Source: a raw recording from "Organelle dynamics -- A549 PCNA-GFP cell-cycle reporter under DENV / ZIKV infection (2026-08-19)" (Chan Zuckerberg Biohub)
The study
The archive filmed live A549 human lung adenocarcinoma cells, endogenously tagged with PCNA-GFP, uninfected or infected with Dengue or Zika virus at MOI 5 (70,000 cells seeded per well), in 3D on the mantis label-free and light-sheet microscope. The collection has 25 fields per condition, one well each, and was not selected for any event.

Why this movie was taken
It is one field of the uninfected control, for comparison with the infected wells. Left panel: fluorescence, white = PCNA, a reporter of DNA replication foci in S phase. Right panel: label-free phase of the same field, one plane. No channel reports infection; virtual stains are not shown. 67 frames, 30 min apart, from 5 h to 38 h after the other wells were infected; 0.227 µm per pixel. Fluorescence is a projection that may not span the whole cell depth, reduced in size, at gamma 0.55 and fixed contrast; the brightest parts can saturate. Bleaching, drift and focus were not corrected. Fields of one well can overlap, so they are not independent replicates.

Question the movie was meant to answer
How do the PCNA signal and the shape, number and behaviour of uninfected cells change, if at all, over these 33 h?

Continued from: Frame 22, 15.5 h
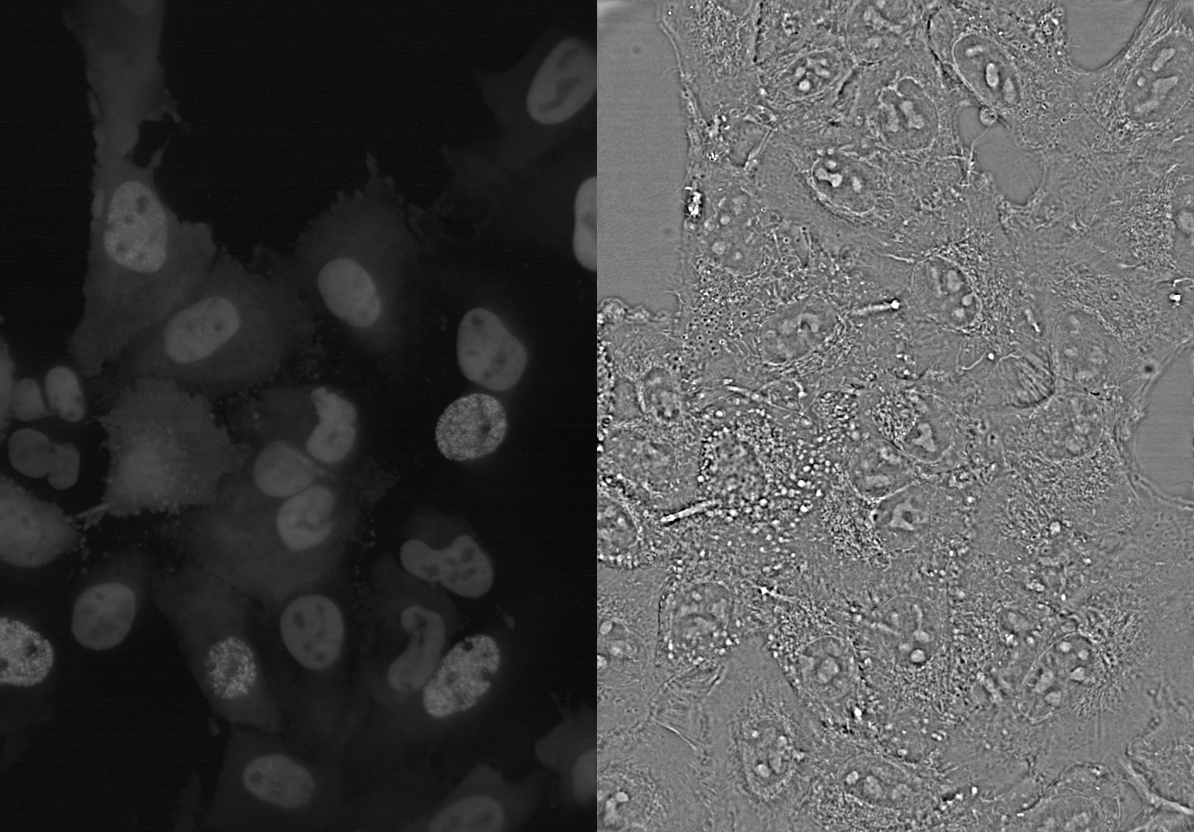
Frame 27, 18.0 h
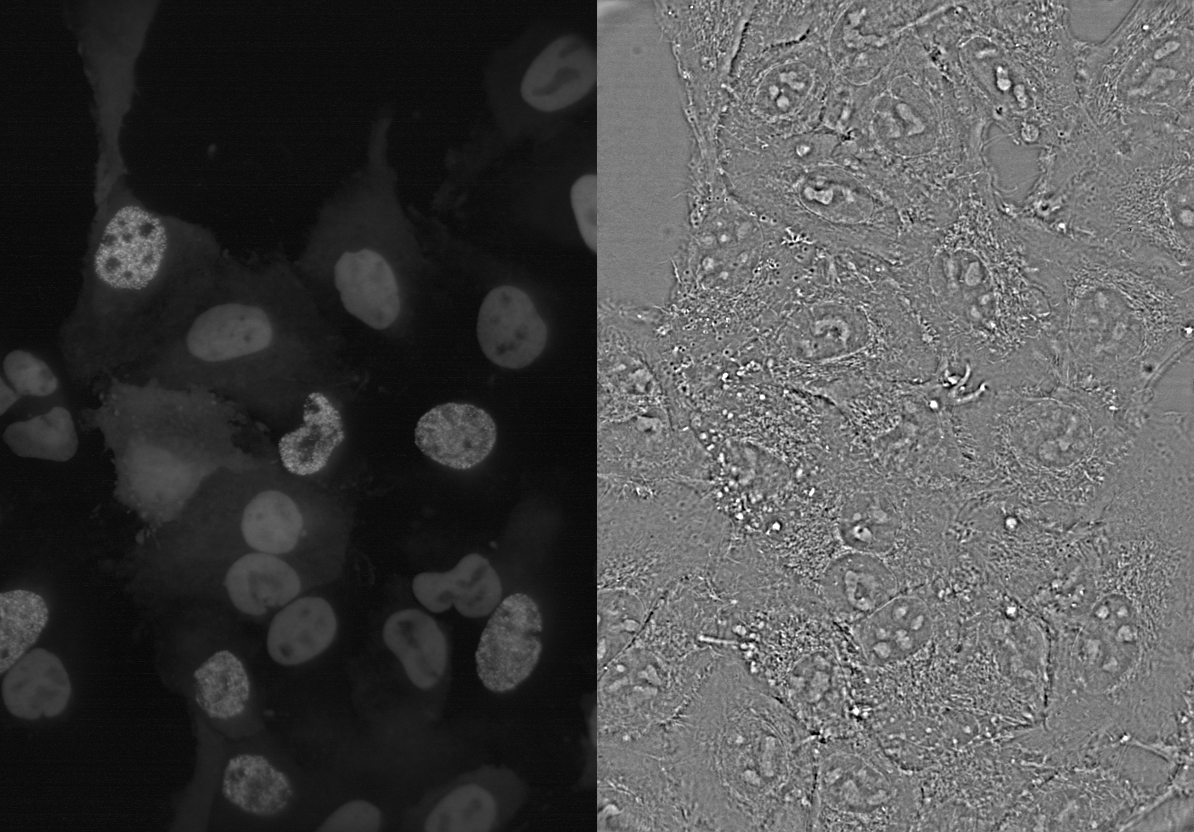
S phase is now recruiting the post-mitotic population: three more nuclei load PCNA, no cell divides, and seven visible nuclei carry foci. The bean-shaped mid-field nucleus goes from smooth to bright, discrete foci by 16.0 h, with the nucleoplasm darkening between them, so soluble clamps are probably being drawn onto many forks in under 30 min. The foci persist to 18.0 h, favouring replication over brief repair. This cell and the mid-right entrant were the knobbly pair at 5.0 h; if they are sisters, they entered S phase about 3.5 h apart. The upper-left nucleus is confirmed in S, and the bottom nucleus, sister of the lower-middle one, follows by about 16.5 h. The first three entrants still have fine, dense foci about 5 h in, so they have not reached the coarse late-S pattern.

The apparently binucleate cell keeps two smooth nuclei in one cytoplasm, probably both in G1. The lower-right curved nucleus loosens but stays indented, like its lobed neighbour. The granular left-side daughter still has much PCNA in its cytoplasm about 4.5 h after division, but its central signal has climbed from roughly 1.9 to 2.4 times the cytoplasm since 15.5 h. This favours slow import over a lasting block.

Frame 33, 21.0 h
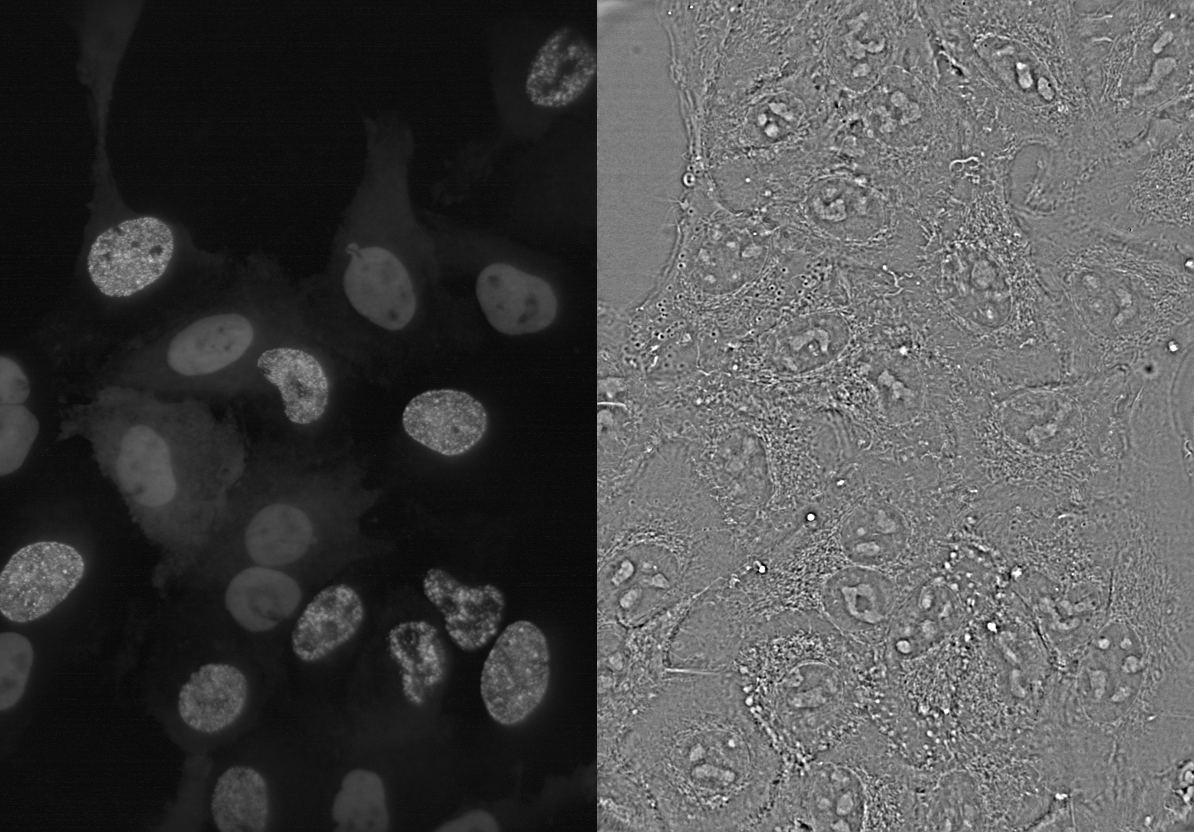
S-phase entry spreads further: four more nuclei load PCNA, no cell divides, and 11 visible nuclei now carry foci. The upper-right nucleus and the oval one below the binucleate cell switch from smooth to focal between 20.0 and 20.5 h. The oval one comes from the division at 12.5 h, a G1 of about 8 h. The two indented lower-right nuclei follow together by 21.0 h. They trace back to the daughters of the lower-right sphere that split at 10.5 h, so these sisters shared a G1 of about 10.5 h.

New entrants show bright foci over dark nucleoplasm, as the mid-field bean-shaped nucleus did at 16.0 h. That nucleus now has finer foci and brighter nucleoplasm, probably because PCNA accumulates as S phase advances. The first entrants remain finely speckled about 8 h in.

The granular left-side daughter gains an outlined PCNA-rich nucleus by 18.5–19.0 h, with dark nucleoli by about 19.5 h, so its nuclear recovery took 5–6 h. Both nuclei of the binucleate cell stay smooth, probably still in G1. So does the upper daughter from the 12.0 h division, whose nucleus puts out a small PCNA-containing bud at 20.0 h.

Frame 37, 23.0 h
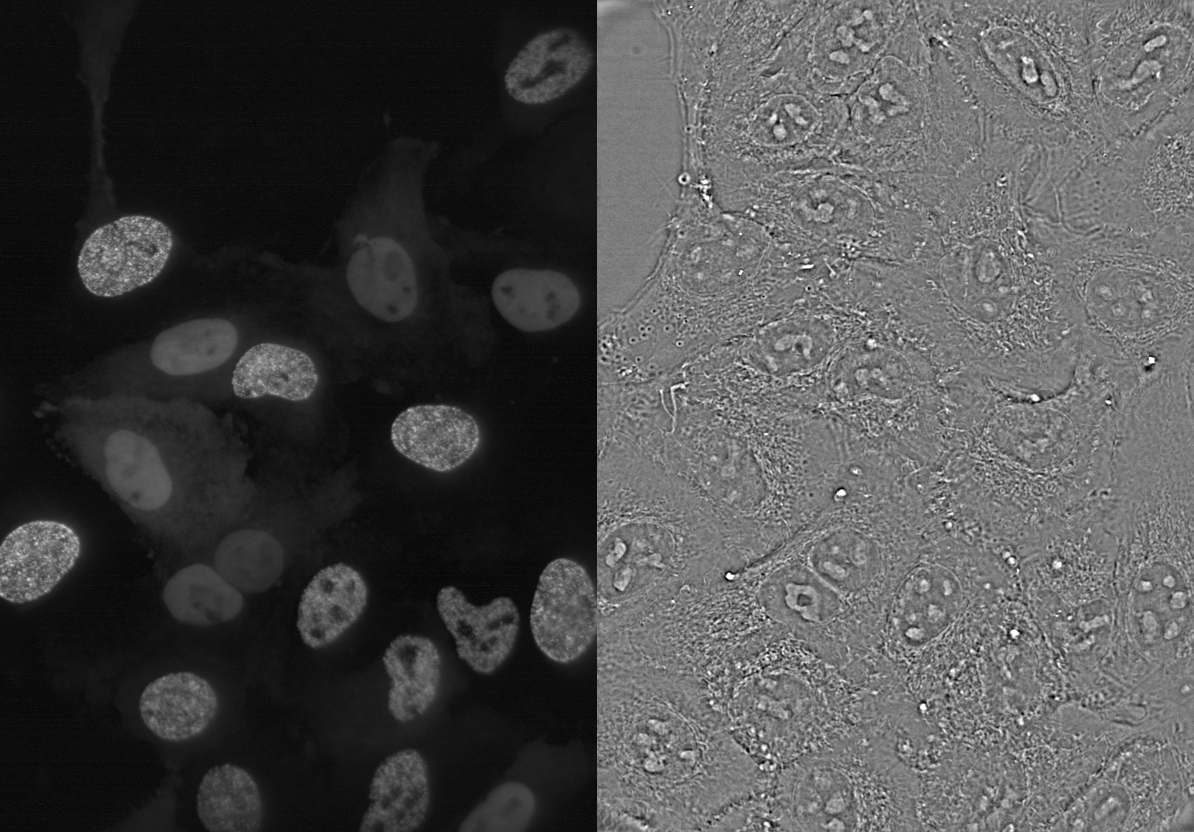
S phase deepens rather than turning over: one more nucleus starts replicating, none finishes, and no cell divides, leaving 12 visible nuclei with foci. The bottom-middle nucleus is smooth at 21.0 h and speckled by 21.5 h, repeating the fast PCNA loading of earlier entrants.

The oval nucleus, the two indented ones and the upper-right one lose their coarse, bright clusters over dark nucleoplasm for finer, more even foci, while nucleoli stay dark. This is the course the bean-shaped nucleus took, and probably reflects forks spreading over more chromatin as PCNA accumulates. The indented pair still change together, fitting the sister reading.

Mid-right, the first entrant develops brighter foci and an accentuated rim by 22.5–23.0 h, about 10 h in. That suggests mid S, when peripheral chromatin is copied, but not yet the sparse, large late-S foci.

The apparently binucleate cell's nuclei stay smooth and unequal in PCNA. A line now lies between them; it could be abutting envelopes or a cell boundary, so failed cytokinesis is less certain.

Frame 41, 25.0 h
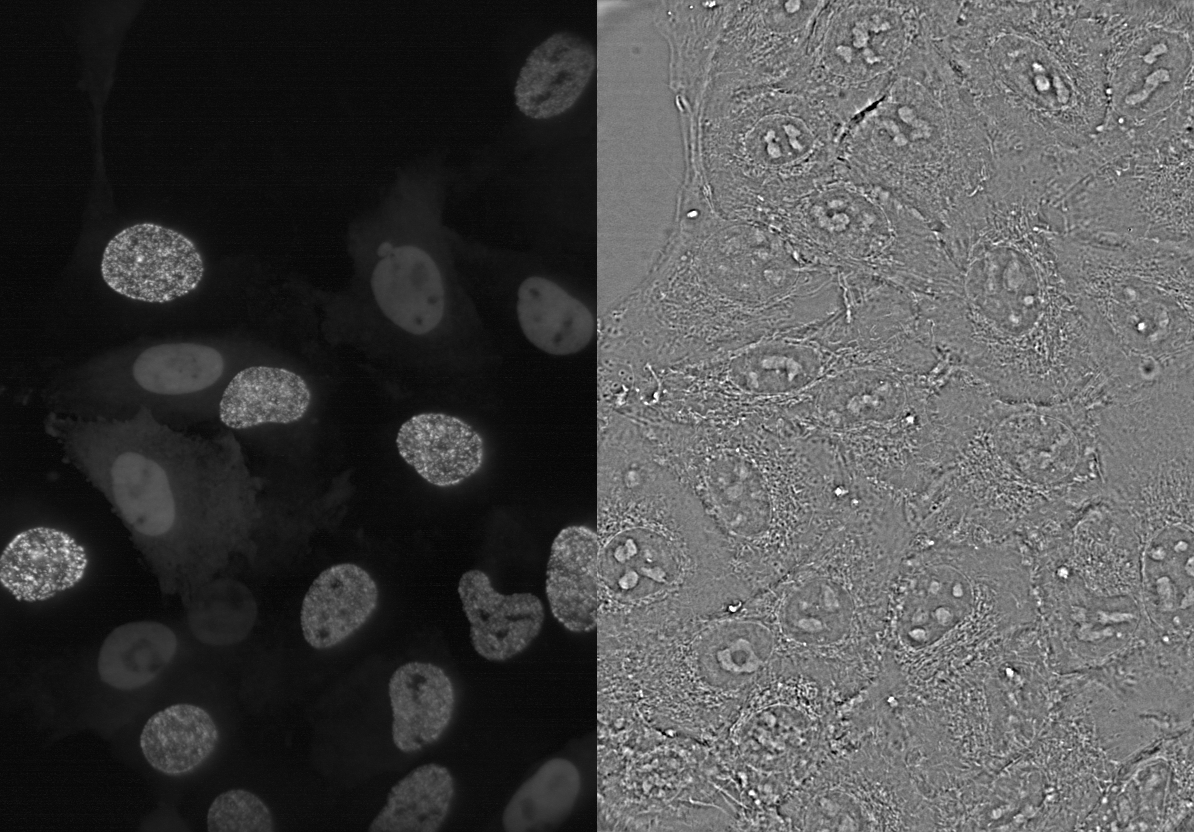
S phase advances through its middle in the earliest entrants, with no visible nucleus joining or leaving it: the same 12 carry foci. The mid-right, left-edge and upper-left nuclei gather PCNA into larger, brighter clusters, many at the rim, by 24.5–25.0 h, which supports a move to mid or late S, when forks cluster in later-replicating chromatin. The first entrants are now about 12 h into S, and none shows the few large dots that preceded the earlier exits. Later entrants keep finer foci.

A PCNA-dark cell at the lower left edge rounds into a sphere at 24.0 h and is flattening by 24.5 h. It probably divided, again showing that weakly tagged cells cycle, though the field edge hides part of the event.

The supposed binucleate cell's nuclei come apart by 24.5 h and lie a short way apart at 25.0 h, with granular organelles between them. No cell border is visible in the gap, and nuclei can drift within one cytoplasm, so this does not decide between a binucleate cell and two neighbouring daughters. Both stay smooth, with unequal PCNA, which would be odd if they shared one soluble pool.

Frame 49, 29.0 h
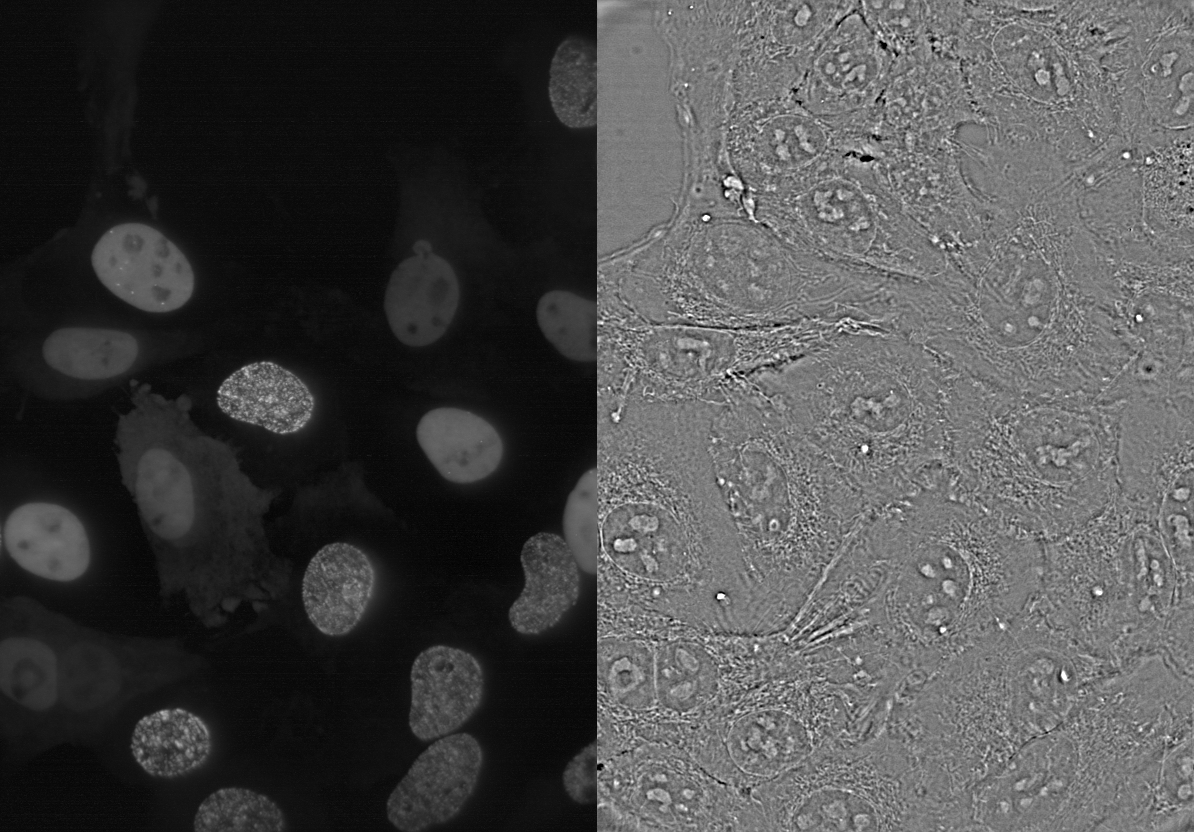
The first cohort finishes S phase: the left-edge, right-edge, mid-right and upper-left nuclei appear to enter G2, while eight others keep replicating and one joins them. That newcomer, a smooth nucleus at the lower right edge, fills with foci between 25.5 and 26.0 h. In the first cohort, foci sharpen into large, bright clusters by 26.5–27.5 h. The left-edge nucleus goes from crowded clusters to a few dots in half an hour and is smooth by 28.0 h; the right-edge one follows by 28.5 h and the other two by 29.0 h, with tiny dots left in the upper-left nucleus. Late forks probably finish nearly together, returning clamps to the brightening nucleoplasm. S phase lasted roughly 13–16.5 h in these cells; the end came within about 1–2 h.

The bean-shaped nucleus and the small lower-left one develop brighter clusters, so they are probably next.

The paired smooth nuclei abut again by 26.5–27.0 h and travel together in one spindle-shaped cytoplasm, which restores the binucleate reading without proving it.

Near the upper edge, PCNA-dark cells retract on fibres at 26.5 and 28.0 h, and a pair of compact bodies at 28.5 h then flattens. They probably divided; no bright cell enters mitosis.

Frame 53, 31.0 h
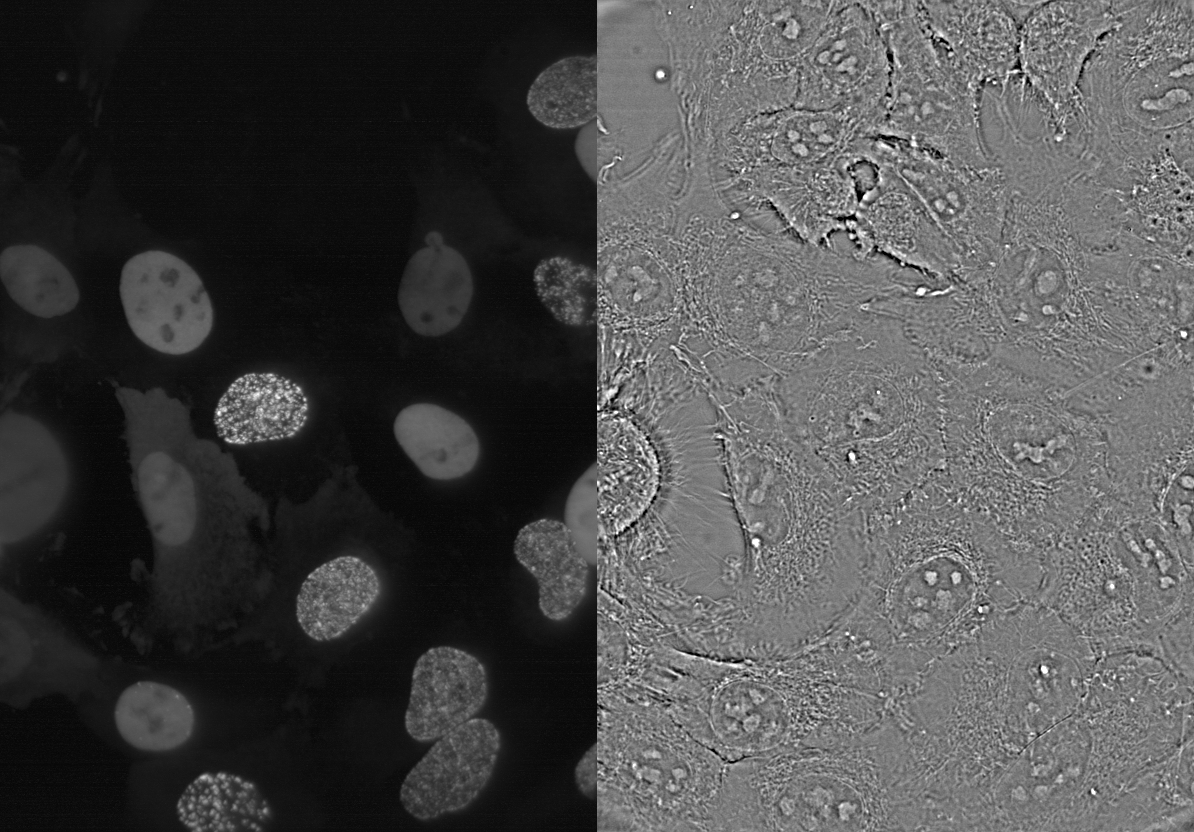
The second cycle now reaches mitosis, the first PCNA-bright cell to do so since the earlier wave. The left-edge cell, in G2 from about 28.0 h, shows a mottled nucleus with fading nucleoli at 30.5 h, probably chromosome condensation. By 31.0 h it is a sphere on retraction fibres, with PCNA dimmed and dispersed after envelope breakdown and excluded from a faint plate. Its G2 of roughly 2.5–3 h is near the short end of the first wave's range.

Behind it, the small lower-left nucleus ends S phase abruptly: large bright foci at 30.5 h leave a nearly smooth nucleus with tiny rim dots by 31.0 h, after about 16 h. The bean-shaped and bottom nuclei coarsen towards late S. A smooth nucleus near the right edge gains foci between 30.0 and 30.5 h. It belongs to one of the knobbly cells present at 5.0 h and has been smooth since, so it waited at least 25 h. Either its G1 was very long or it has left a quiescent state.

Two PCNA-dark cells near the upper edge round up, show plate-like bars at 30.5 h and appear as daughter pairs by 31.0 h, so dividing cells are undercounted by PCNA alone.

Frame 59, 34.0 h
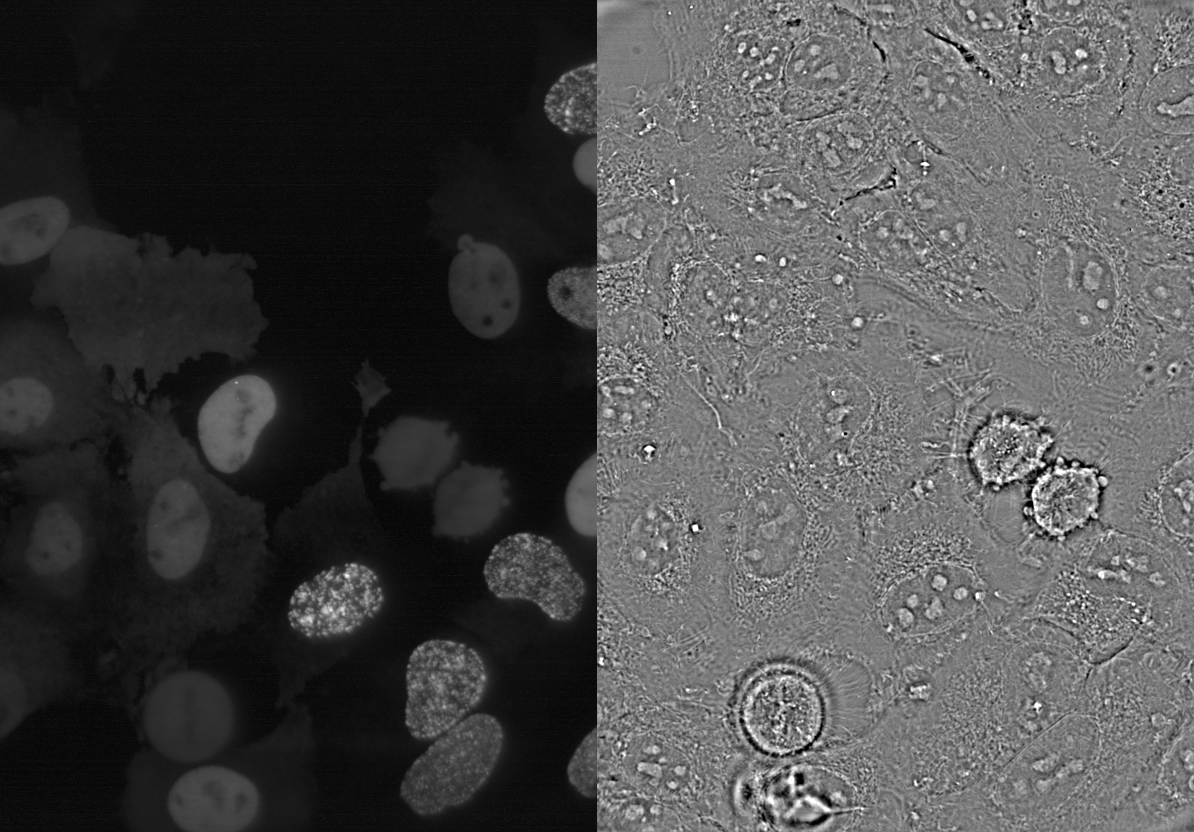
The second mitotic wave builds as the first cohort leaves G2. The left-edge sphere is already two blebbing cells at 31.5 h; they flatten and regain nuclear PCNA from 32.0 h. The upper-left nucleus is intact at 32.0 h; PCNA fills the cell at 32.5 h, and it is furrowed by 33.0 h, so envelope breakdown to cleavage took under an hour. Its progeny respread with no clear PCNA-rich nuclei yet. The mid-right cell rounds by 33.5 h and is two blebbing daughters by 34.0 h, when the small lower-left cell is a sphere with a faint plate. G2 ranged from about 2.5 to 4.5 h, and the right-edge nucleus still appears to be in it after more than 5 h, so G2 is again uneven, as in the first wave.

Near the upper edge, a PCNA-dark cell retracts on fibres at 33.0 h and probably divides.

The bean-shaped nucleus shows S phase ending: sparse, intense foci at 33.0 h leave tiny dots over brightened nucleoplasm by 33.5 h, after about 17 h. The bottom nucleus exited by 31.5–32.0 h. The central-lower nucleus coarsens towards late S.

